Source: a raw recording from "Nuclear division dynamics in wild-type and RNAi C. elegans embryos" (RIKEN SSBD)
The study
A collection of 3D time-lapse recordings of early C. elegans embryos, either wild type or with one gene silenced by RNAi, made to measure nuclear division dynamics.

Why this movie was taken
It is one of several wild-type (N2) recordings in the collection, with no gene silenced; the RNAi recordings can be compared with it. It was not chosen for what it shows and may be uneventful. Imaging is label-free DIC: there is no fluorescent marker, and grey levels show optical relief, not the amount of any molecule. The six panels are six focal planes of the same embryo, 3.5 µm apart, in reading order (top row left to right, then bottom row), so a nucleus can pass from one panel to the next and one object may appear in neighbouring panels. Scale 0.158 µm per pixel. There are 180 frames, 40 s apart, from 0 to 119.3 min of recording; time since fertilisation is not recorded. Anterior is not marked. Each frame was shrunk and divided by its median brightness, so overall brightness changes over time cannot be interpreted. 26 frames are missing from this copy and are black; these are gaps in the file, not events.

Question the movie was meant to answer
When and where do nuclei divide in an untreated early embryo, and how do their number and positions change over time?

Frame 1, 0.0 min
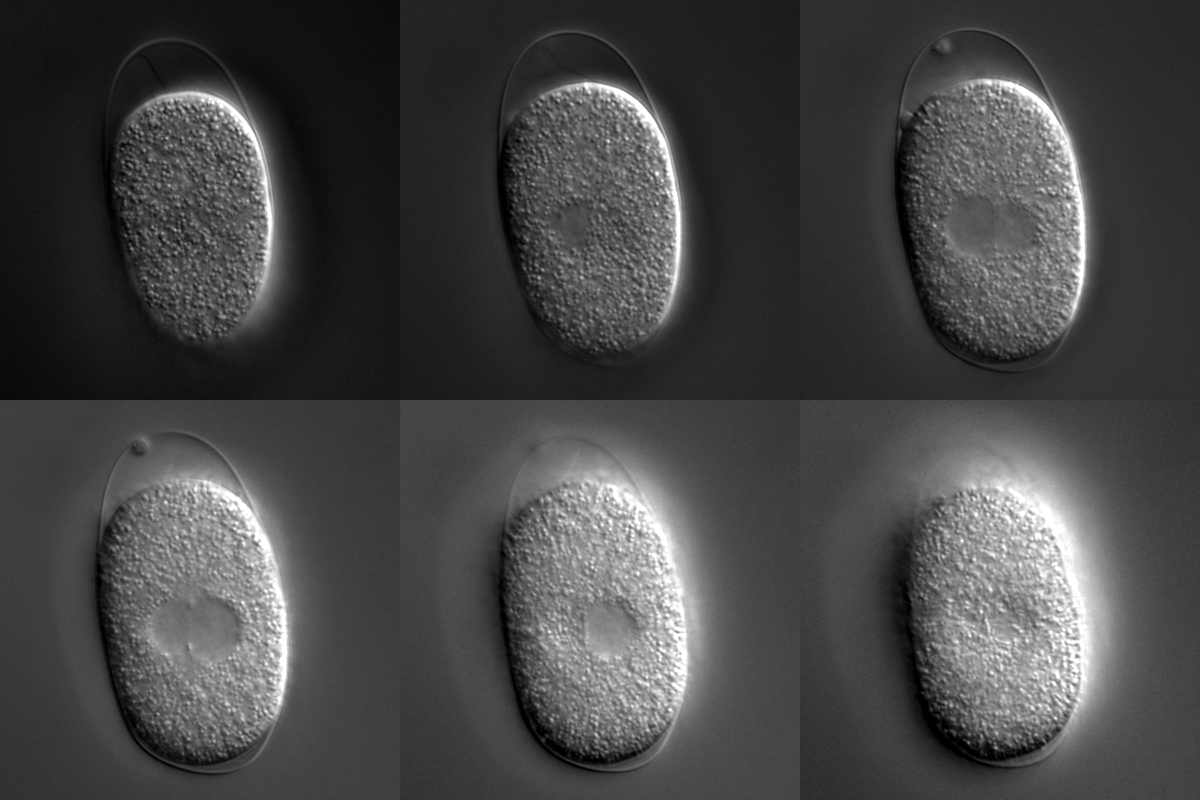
This is a single-cell *C. elegans* zygote inside its eggshell. Yolk granules and other organelles make the cytoplasm grainy in DIC, while nuclei exclude them and appear as smooth discs. In other work on this embryo, the sperm brings in the centrosomes and sets the posterior pole. PAR proteins then polarise the cortex, and microtubules and dynein bring the egg and sperm pronuclei together, then centre and rotate them. Cortical pulling shifts the first spindle toward the posterior, so cleavage gives a larger AB and a smaller P1, which divide at different times. This unperturbed recording will follow that timing and geometry as a baseline for the RNAi embryos.

The zygote is now late in its first prophase: the two pronuclei have met and are pressed together at mid-length, with their boundary still visible and no cleavage furrow. They lie side by side across the short axis, one slightly deeper than the other. Because centrosomes normally sit at the groove between pronuclei, the spindle axis has probably already rotated onto the long axis, and envelope breakdown should be near. A small body in the wide space at one end of the shell is probably a polar body, which tentatively marks that end as anterior.

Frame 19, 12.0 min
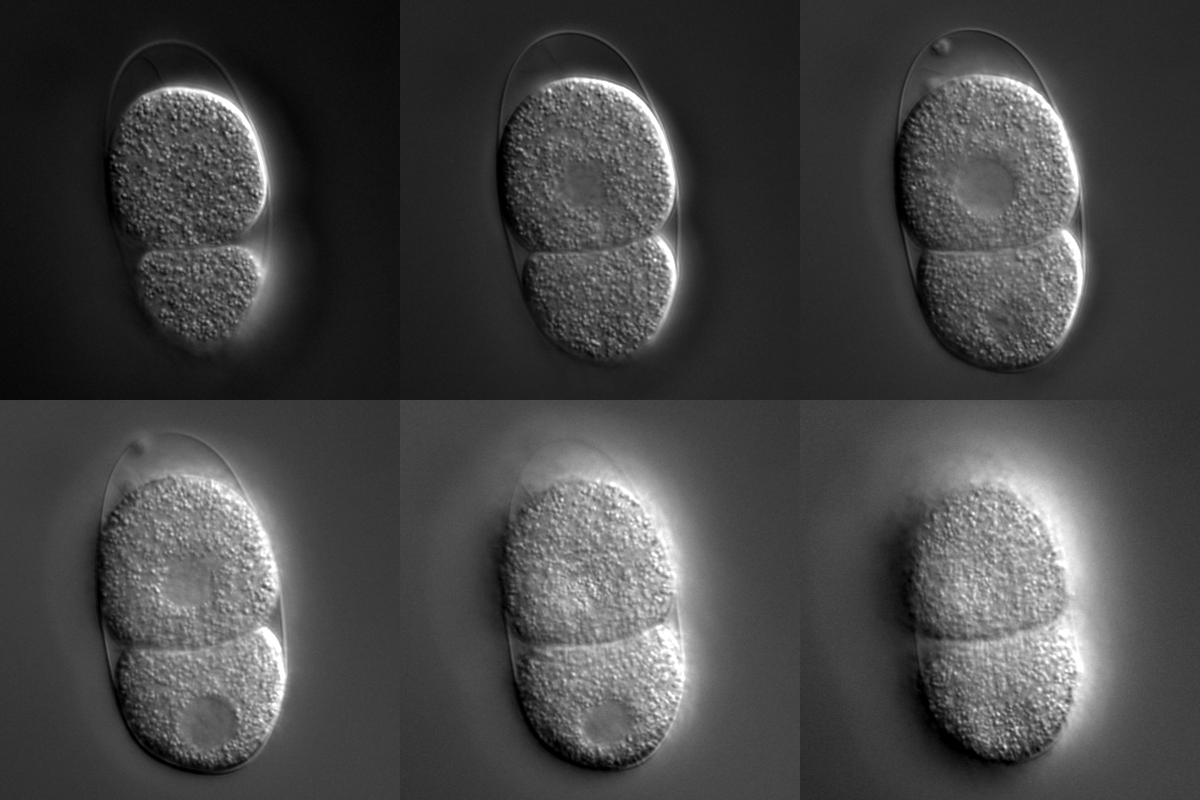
The zygote has completed its first mitosis and split unequally into AB and P1, both now in interphase or early prophase. By 2 min the joined pronuclei had shrunk into a smaller, elongated clear area, and by 3.3 min only a narrow clear track along the long axis remained, so their envelopes had probably broken down and a longitudinal spindle was in place. The furrow first indented the sides at 4.7 min, nearer the end opposite the polar body, and had cut most of the way through by 6.0. This supports the spindle being shifted posteriorly by stronger cortical pulling there. AB takes about 60% of the length and lies on the polar-body side, strengthening the assignment of that end as anterior.

Nuclei re-formed from about 6 min, first as small clear areas beside the new boundary, and then enlarged, probably by importing protein as chromatin decondensed. AB's nucleus moved from near the new boundary to mid-cell, while P1's sits posteriorly. By 12 min deeper clefts flank the contact as both cells round, probably from rising cortical tension. Neither has entered visible mitosis; in other wild-type embryos AB divides first.

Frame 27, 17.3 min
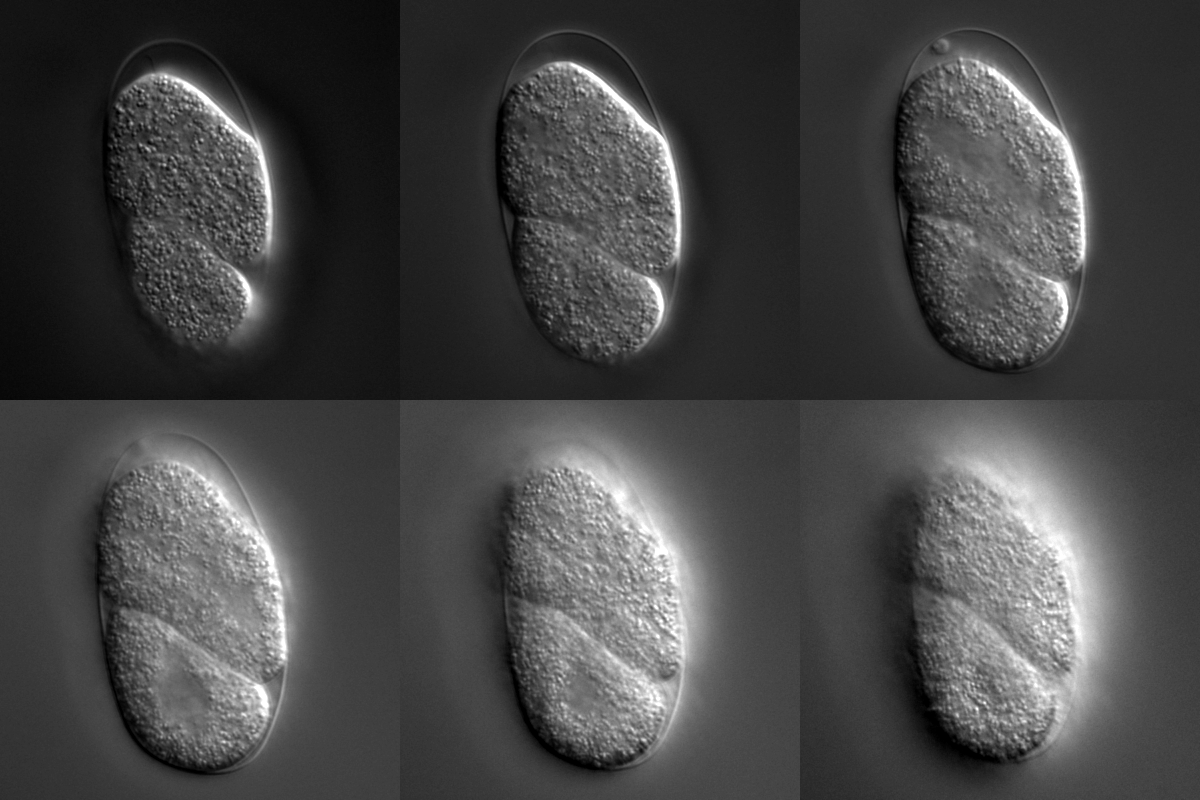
AB has entered mitosis ahead of P1, and the dividing AB is now tilting, skewing the two-cell embryo. AB's nucleus was clear at 14.0 min, fainter and shrinking by 14.7, and nearly lost by 15.3, so its envelope probably broke down around then. By 16.7 min AB had squared off, with a smooth band across its width, consistent with a transverse spindle in or near anaphase.

Within the next 40 s AB tilted sharply, one end sliding posteriorly along the shell wall while the other moved anteriorly. A spindle lengthening in a shell too narrow for it would do this, but in other embryos counter-rotating chiral flows of the cortex also drive the AB skew, whose rate changes with flow while spindle elongation does not (PMC7394549). DIC shows neither flow nor spindle, so both remain possible here. The AB–P1 contact is now oblique, and AB's smooth region runs diagonally. In other embryos the posterior daughter becomes ABp and marks the dorsal side. No AB furrow is clear yet.

P1's nucleus has moved from the posterior toward mid-cell and its clear area persists with an irregular outline, probably in prophase as centrosomes position its spindle.

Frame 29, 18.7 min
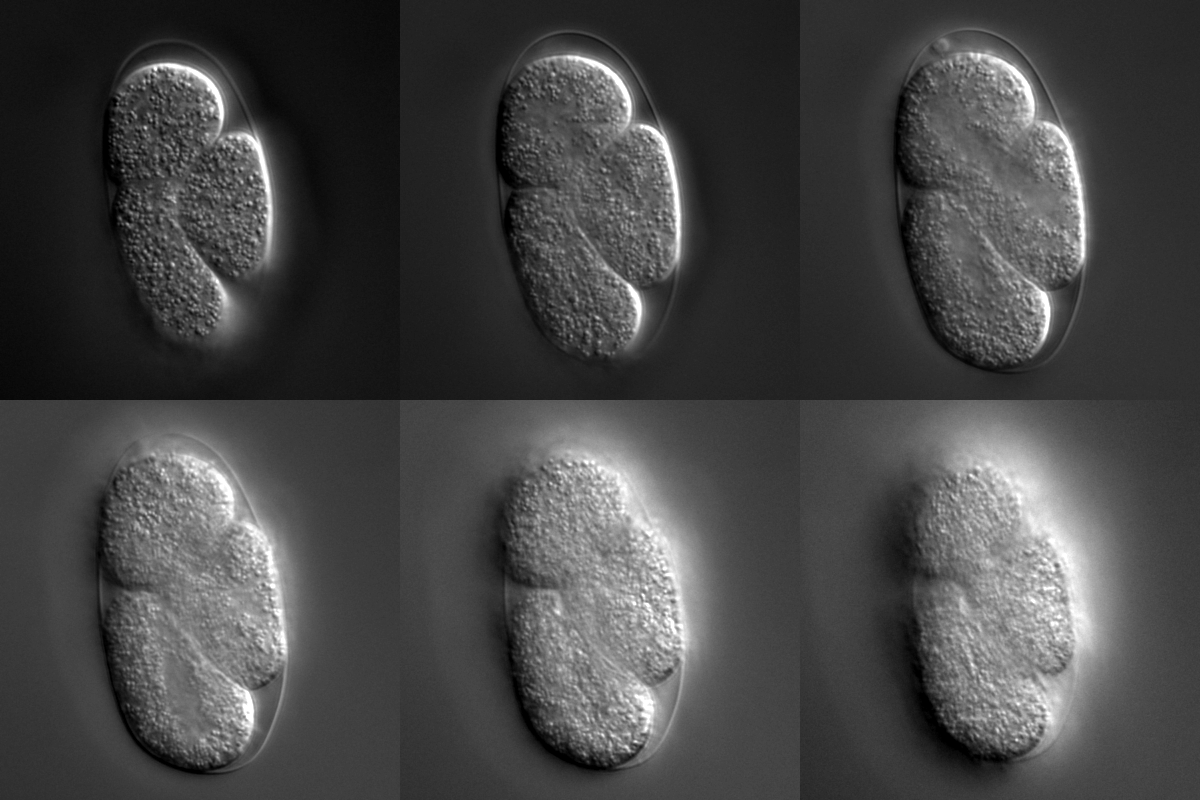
AB is now in cytokinesis, its furrow separating ABa from ABp. By 18.0 min AB was indented on its free side, away from P1, and 40 s later the cleft is deep. A smooth diagonal band still joins the daughters in the middle planes, so they are probably connected around the spindle midzone. The furrow looks one-sided, probably because RhoA-driven actomyosin closes faster from the free surface than where AB adheres to P1.

ABp has slid further posteriorly along the shell while ABa has rounded up and expanded a little into the anterior space. The tilt therefore continues through cytokinesis, which fits either spindle lengthening or chiral cortical flow. By the usual convention, ABp's side becomes dorsal.

P1 is being squeezed against the opposite, prospective ventral, shell wall. Its rounded nuclear area has given way to an elongated clear zone along the cell's length, consistent with envelope breakdown and a longitudinal spindle forming, though late prophase cannot be excluded. P1 therefore trails AB by a few minutes.

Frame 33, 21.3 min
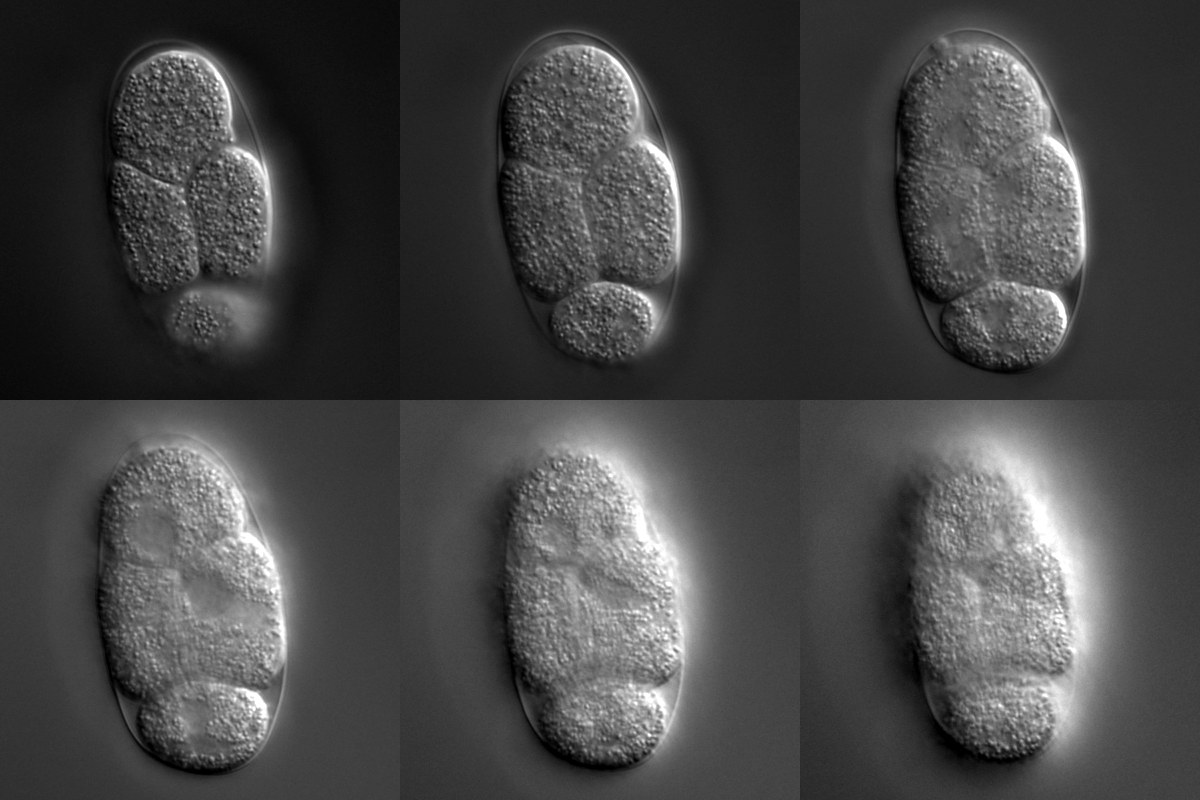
P1 has completed its unequal division, giving the four-cell embryo: ABa anterior, ABp dorsal, EMS ventral and P2 posterior. At 19.3 min P1 was still one long cell, bent around ABp's posterior end, while a boundary already separated ABa from ABp. By 20.0 min P1's furrow had separated most or all of EMS from the smaller P2, about 2 min behind AB's cleavage. That speed makes late prophase at 18.7 min unlikely; a spindle was probably already in place along P1. The smaller P2 fits a posteriorly displaced spindle, as in the zygote.

ABp has settled between ABa and P2, against EMS, giving the usual diamond packing. In other work, P2 signals through these contacts, via Notch to ABp and Wnt to EMS, making them differ from their sisters.

By 21.3 min ABa has a rounded clear nucleus and ABp an oblong clear area, both near their shared boundary. Less distinct clear zones in EMS and P2 suggest their nuclei are re-forming slightly later.

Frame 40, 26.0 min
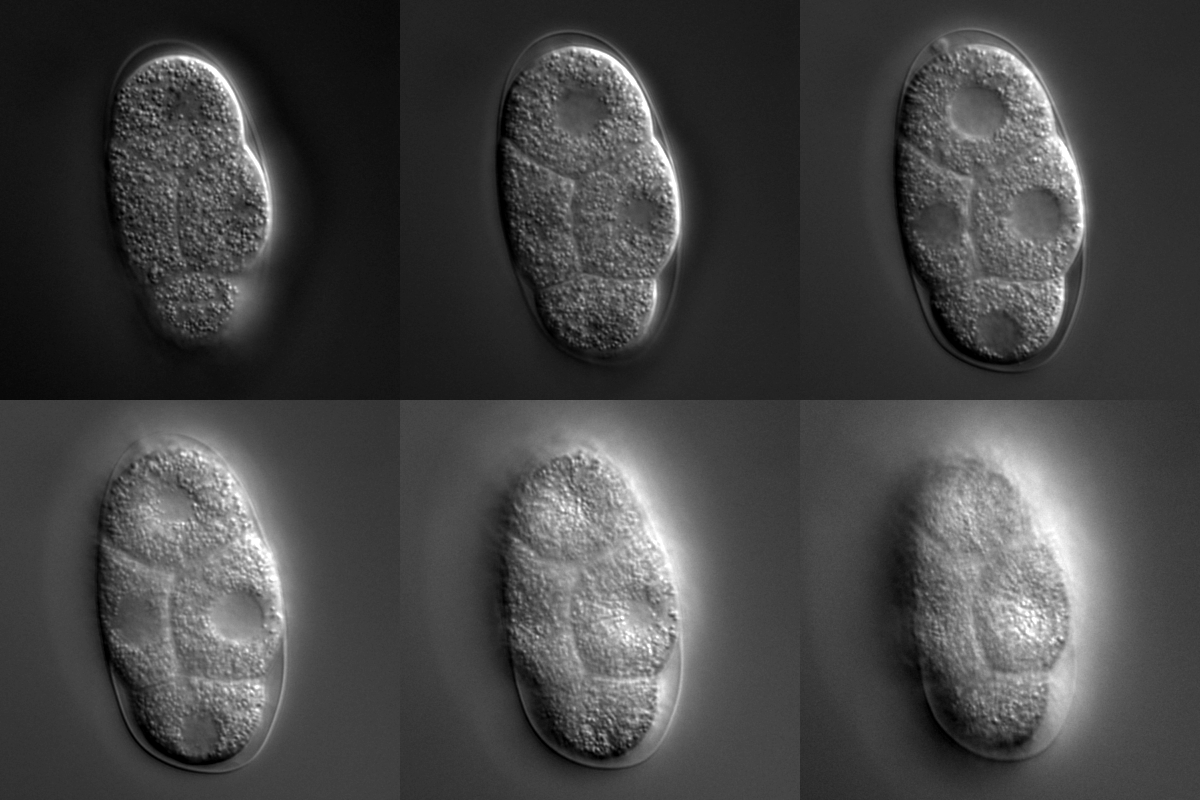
The embryo is between divisions: all four cells have rebuilt their nuclei, and none has visibly started mitosis. The AB daughters' nuclei became round discs first, by 22.7 min, while EMS's was distinct only by about 24 min, which supports the lag inferred earlier. ABa and ABp now have the largest nuclei, consistent with their head start and larger cytoplasmic supply for nuclear import, probably alongside DNA replication.

The nuclei have also left the positions where telophase placed them. ABa's moved anteriorly and up through the focal planes, ABp's moved dorsally, and EMS's shifted from near P2 toward mid-cell after 24.7 min. Centrosomal microtubules and dynein probably drive this. P2's nucleus lies near the middle of its small cell.

Meanwhile the cells have flattened together, and the clefts around P2 have shrunk as its contacts with EMS and ABp broadened. Cortical tension has probably relaxed after cytokinesis, letting adhesion spread and enlarging the interfaces across which P2 is known to signal.

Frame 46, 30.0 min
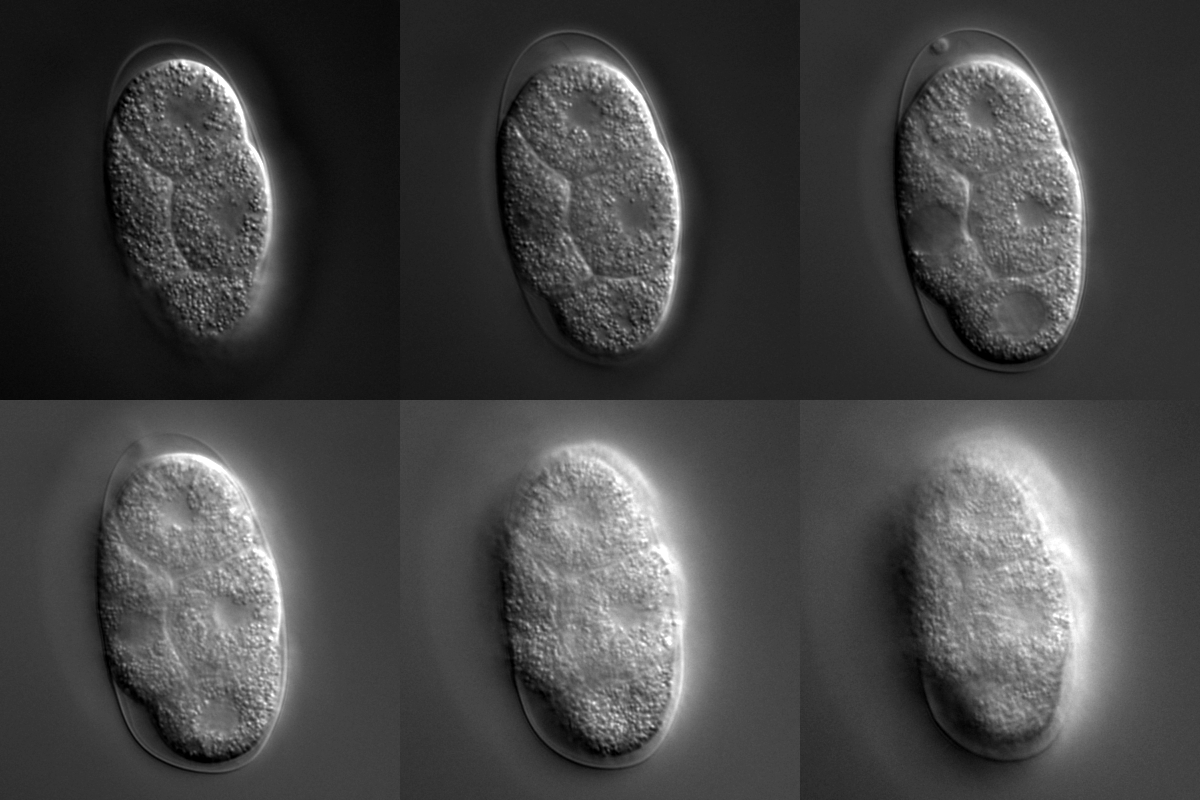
ABa and ABp have entered mitosis together, while EMS and P2 remain behind. The AB daughters' nuclei were still clear discs at 28.0 min, then faded and shrank; by 30.0 min only small, irregular clear areas remain, so their envelopes have probably broken down and spindles are assembling. Neither cell shows a furrow. AB lost its nucleus near 15 min, making this cycle about 14 min. EMS still has a rounded nucleus, and P2's has enlarged, consistent with continued interphase import. In other work, unequal PLK-1 and CDC-25 plus stronger checkpoint delay slow the P1 lineage.

P2 has also shifted dorsally against ABp from about 27 min, closing the dorsal cleft while a ventral one opened beside EMS. Changes in cortical tension or adhesion could drive this. The anterior space widened as ABa drew back, probably partly through mitotic rounding, although an apparent focal shift at 30.0 min makes small depth changes unreliable.

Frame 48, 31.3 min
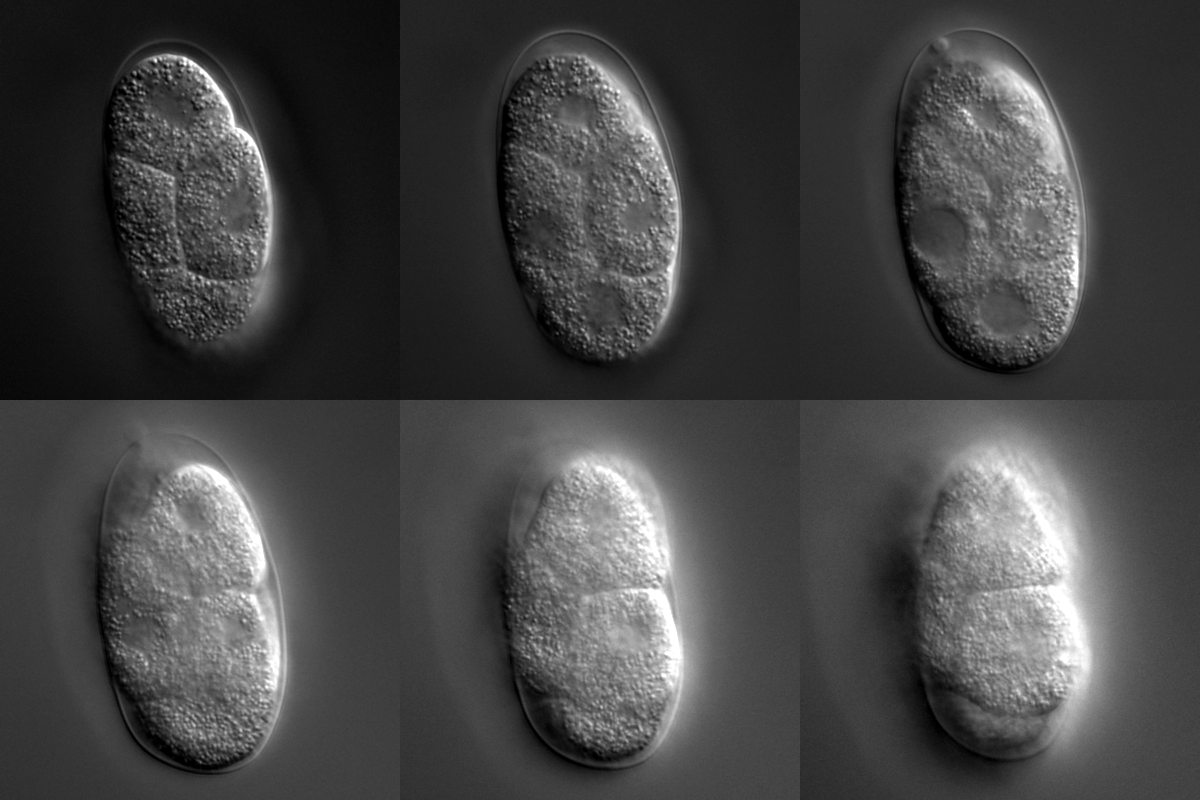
ABa and ABp are in late mitosis, probably anaphase or early cytokinesis, with spindles lying mostly along the optical axis, which is the left–right axis here. Clear zones in each cell now lie in both the shallow and the deep planes, while the mid-depth cytoplasm is blurred and smoother. They are probably aster regions or re-forming nuclei, and any furrow between them would lie nearly face-on and unresolved.

Both divisions are also skewing: since 30.0 min, the shallow ABa–ABp boundary has moved anteriorly and the deep one posteriorly. A focal shift alone would not explain these opposite movements. In other wild-type embryos, chiral actomyosin flows tilt these spindles, placing the left daughters anteriorly and breaking left–right symmetry. The shallow side is therefore probably the left.

EMS and P2 keep distinct nuclei, so the lineage lag persists. The ventral cleft between them has largely closed, while ABp's deep half bulges toward P2, suggesting the dividing cells are repacking their neighbours.

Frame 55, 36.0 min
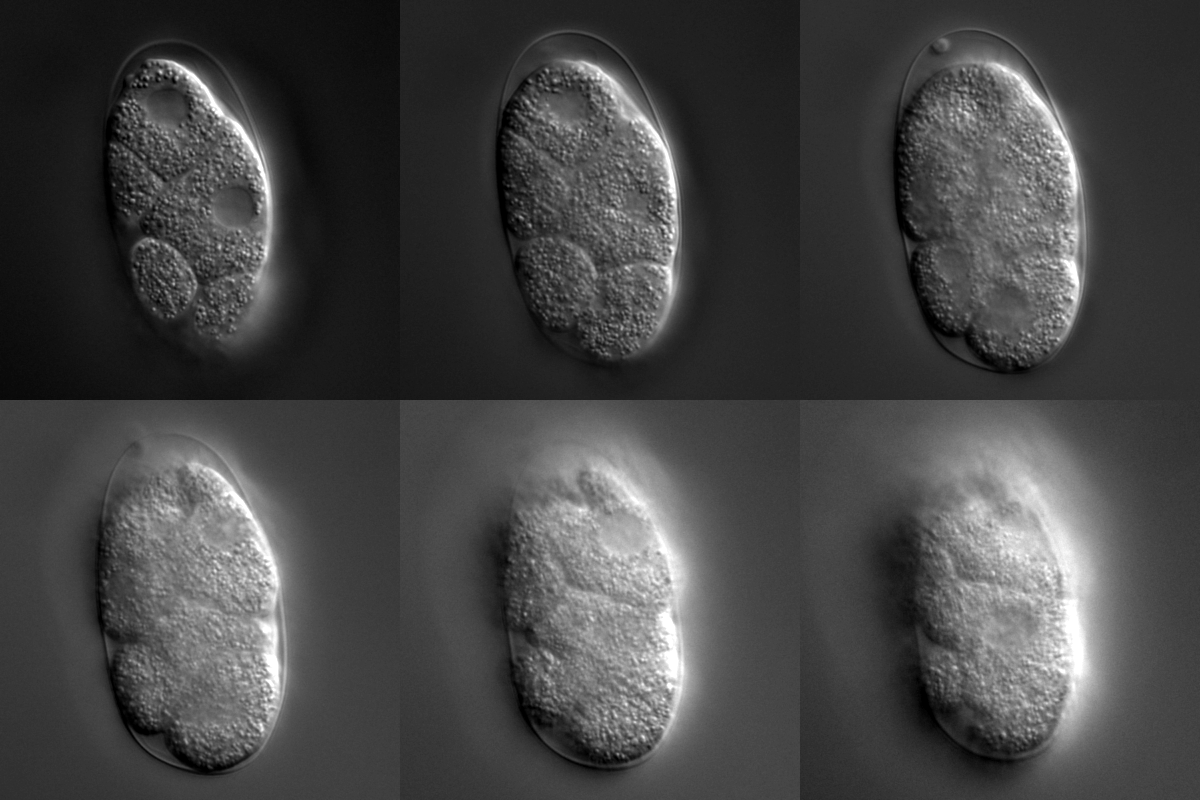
EMS has now divided along the anterior–posterior axis into MS and E, giving a seven-cell embryo. EMS's nucleus moved toward mid-cell by 32.7 min and was still round but fading at 33.3. By 34.0 an elongated clear zone along the cell had replaced it, as expected of envelope breakdown and a longitudinal spindle. By 34.7 min EMS was elongated, and by 35.3 a rounded E had separated posteriorly, leaving MS ventral to the AB cells. In other work, Wnt and Src signalling from P2 aligns this spindle and makes E the gut founder; here only the geometry is visible.

The AB divisions are complete. ABal and ABpl have clear round nuclei in the shallow planes, and ABar and ABpr less distinct ones in the deep planes, somewhat farther posterior. This strengthens the reading of left–right spindles skewed so that left daughters lie anteriorly.

P2 shows a clear area whose edge has blurred since 35.3 min, so it may be entering mitosis, but it has no furrow and lags EMS. Deep clefts flank E against MS/ABpl and P2, probably because post-mitotic cortical tension keeps E rounded before adhesion spreads.

